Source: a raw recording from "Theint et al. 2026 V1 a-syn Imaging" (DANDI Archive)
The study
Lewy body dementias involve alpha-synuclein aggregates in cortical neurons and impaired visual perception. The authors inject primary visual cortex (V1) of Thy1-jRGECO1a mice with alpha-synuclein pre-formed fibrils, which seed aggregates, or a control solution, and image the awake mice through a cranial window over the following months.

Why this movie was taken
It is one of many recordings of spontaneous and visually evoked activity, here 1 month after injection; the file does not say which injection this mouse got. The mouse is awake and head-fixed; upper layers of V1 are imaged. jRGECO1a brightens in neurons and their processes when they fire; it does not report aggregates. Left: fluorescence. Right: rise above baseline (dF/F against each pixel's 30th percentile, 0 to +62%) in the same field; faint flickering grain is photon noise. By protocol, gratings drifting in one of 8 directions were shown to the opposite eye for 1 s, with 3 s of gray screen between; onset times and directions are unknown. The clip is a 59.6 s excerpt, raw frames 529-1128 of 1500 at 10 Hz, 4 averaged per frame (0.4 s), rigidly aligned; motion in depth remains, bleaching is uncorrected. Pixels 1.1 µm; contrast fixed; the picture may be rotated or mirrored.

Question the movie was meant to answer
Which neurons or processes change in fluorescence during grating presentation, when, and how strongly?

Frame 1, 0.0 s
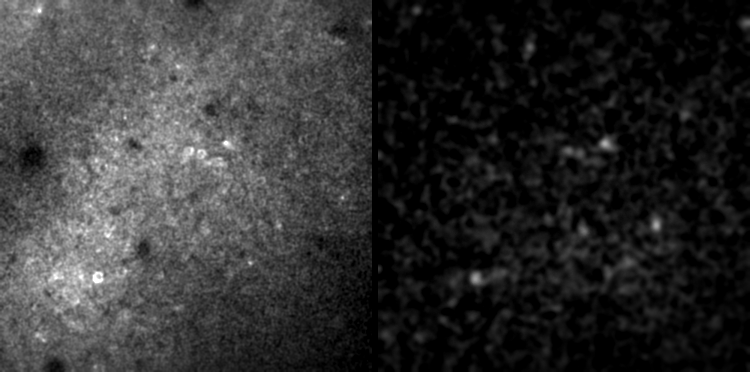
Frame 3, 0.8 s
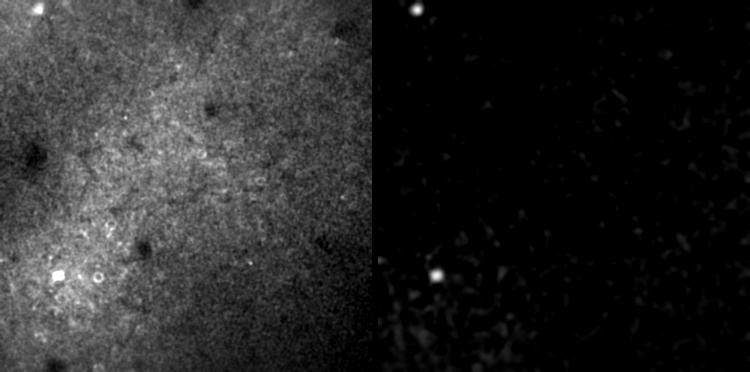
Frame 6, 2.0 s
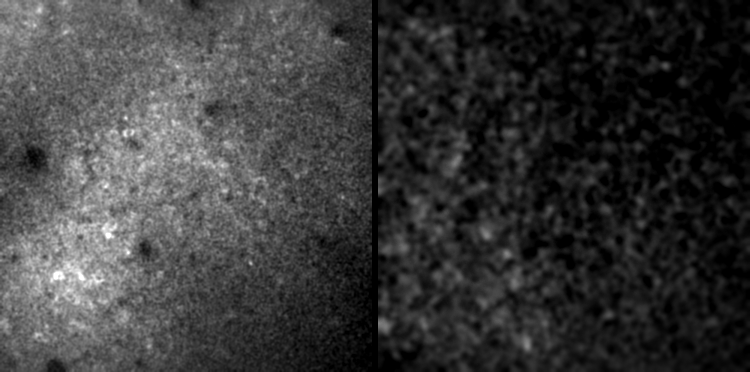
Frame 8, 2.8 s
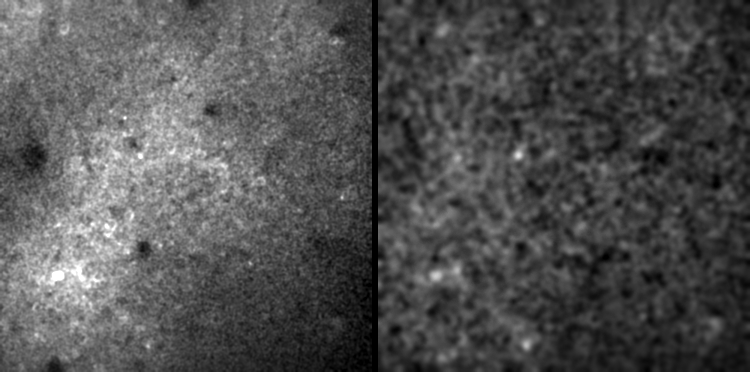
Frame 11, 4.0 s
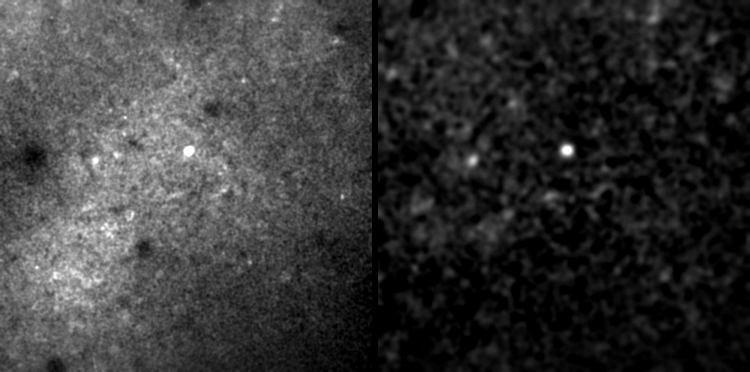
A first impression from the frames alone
Possible 32 s repeat of activity, as if eight directions ran in a fixed order. Several sites seem to repeat after about 32 s, which equals 8 directions x 4 s. In the kymograph, the vessel-side cell has similar strength in paired cycles: strong near 3.6 and 35.6 s, intermediate near 11.2 and 43.4 s, faintest near 15 and 47 s, strong near 19.6 and 51.4 s, weak near 23.6 and 54.6 s, strong near 27.4 and 59.6 s. The frames at 27.2 and 59.6 s share the vessel-side pair, the mid-field soma and the same far-side element. The edge element beyond the bright somata stands out at 6.8 and again at 38.8 s. The mid-field soma matches in five of seven paired cycles (yes at 3.6/35.6, 11.6/43.6, 27.2/59.6; no near 7/39 and 19/51), but it fires near 15 and 23.6 s and not near 47 and 55 s. Inference: the stimulus order may repeat in blocks, so tuning could be recovered without the log. The pattern was picked out afterwards from under two blocks, and the 8 s alternation alone makes part of the match in the vessel-side cell.

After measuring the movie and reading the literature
Grating directions seem to loop every 32 seconds
The pattern of active cells in mouse visual cortex recurs every 32 seconds in three of four grating movies and not detectably in two movies without gratings, so the eight grating directions were probably shown in one repeating order in those three.

Two tests that would settle this cannot be run: there is no stimulus log, and only 600 of 1500 frames (under two blocks) are available. What follows is seen in activity; the stimulus order is inferred.

A cell tuned to one grating direction fires whenever that direction returns. If eight directions loop in a fixed order at 4 s each, the pattern of active cells should return every 32 s. In this movie it does. Similarity between patterns is highest at exactly 32.0 s, about twice any other multiple of 4 s, and remains the strongest lag after correction over lags and time windows (p=0.0003). It holds with the reader's own cells removed, and against nulls that keep the 8 s alternation or reshuffle the second block (p=0.0006, 0.0005). It is a population effect: 14 of 56 sites repeat individually, against 2.8 expected. Of the five named sites only two pass once alternation is removed; the most eye-catching, vessel-side cell A, does not.

Across movies, 3 of 4 grating recordings show it and 0 of 2 black-screen recordings of the same mouse do. In the three, it falls mostly 0-1.6 s after raw-frame multiples of 40, as if gratings were clocked from the start of recording. Mouse 641 is the exception: its cells are locked to the trials (10 of 10 multiples of 4 s), so a lack of responses is not the reason, yet lag 8 is absent from the response window. Perhaps its order differed. Mouse 598 is clear only in the response window; over whole cycles it ties with lag 3. One uncorrected black-screen test gave p=0.004 at lag 8, which the corrected test does not support (0.10).

Averaging, alignment and excerpting do not explain it. Frames are not copies, and removing residual shift, sharpness and brightness leaves p=0.0007. Behaviour locked to particular gratings is not excluded, but would itself need a repeating order.

Which order is less clear. Only in mouse 301 are patterns four steps apart alike (30 of 167 sites, 8.3 expected), as in 45-degree (or 135-degree) rotation; the main movie has 3 of 56. By block position it agrees with mouse 301 (r=0.55) and not with mouse 598.

The biology is ordinary: tuned V1 cells answering a repeated stimulus. The nearest opened paper, PMC9981605, shows that predictable grating sequences change V1 gain; whether this matters here is untested. The source paper did not open and may simply state the order.

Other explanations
1. Alternation every 8 or 16 s without block repetition: p=0.0006 against, held-out cells. It explains much of cell A. 4%.
2. Order reshuffled each block: p=0.0005 against here. 1% here; open for mouse 641.
3. Motion, focus, arousal or slow rhythm: survives regression of shift, sharpness and brightness, absent in 0 of 2 black-screen movies tested. Behaviour was not recorded, and a movement tied to particular gratings is not excluded; it too would need a repeating order. 4%.
4. Averaging, alignment, baseline or excerpting: none has a 32 s period; analysis used the left panel, not the scaled dF/F; frames are not copies. <1%.
5. Chance: corrected p=0.0003 and two further mice. <1%.

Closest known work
Nearest opened: PMC9981605 (passages): awake mouse V1, two-photon, random versus rotating 30-degree grating sequences; unexpected orientations gave higher gain. Same: predictable orientation sequence in V1. Differs: known, faster, deliberate sequence, expectation effects measured. Left as new: only that the unlogged order in this dataset appears to loop and can be seen from activity.
PMC6448874 (passages): 8 directions, five repeats, pseudo-random order unique to each experiment. Same directions; differs in order.
PMC8643497 (opened, searched words absent): alpha-synuclein seeding and cortical imaging; not about order.
PMC4040453 (abstract only): population decoding in mouse V1 with labels known.
PMC10849505 (abstract only): learned sequence timing in V1.

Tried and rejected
Mean brightness as readout: follows the trial cycle, not specific to 32 s. Mean activity to find onsets: uninformative. Skewness-based site picking missed the two brightest repeating cells, so named sites were measured directly. One order in all mice: by block position main and mouse 301 agree (r=0.55, p=0.005), main and mouse 598 do not (-0.04), nor main and mouse 641 (-0.28). Rotating order in the main movie: template in the top 5% of orders but only 3 of 56 sites at lag 4. Not possible: lags over all 1500 frames; stimulus log.

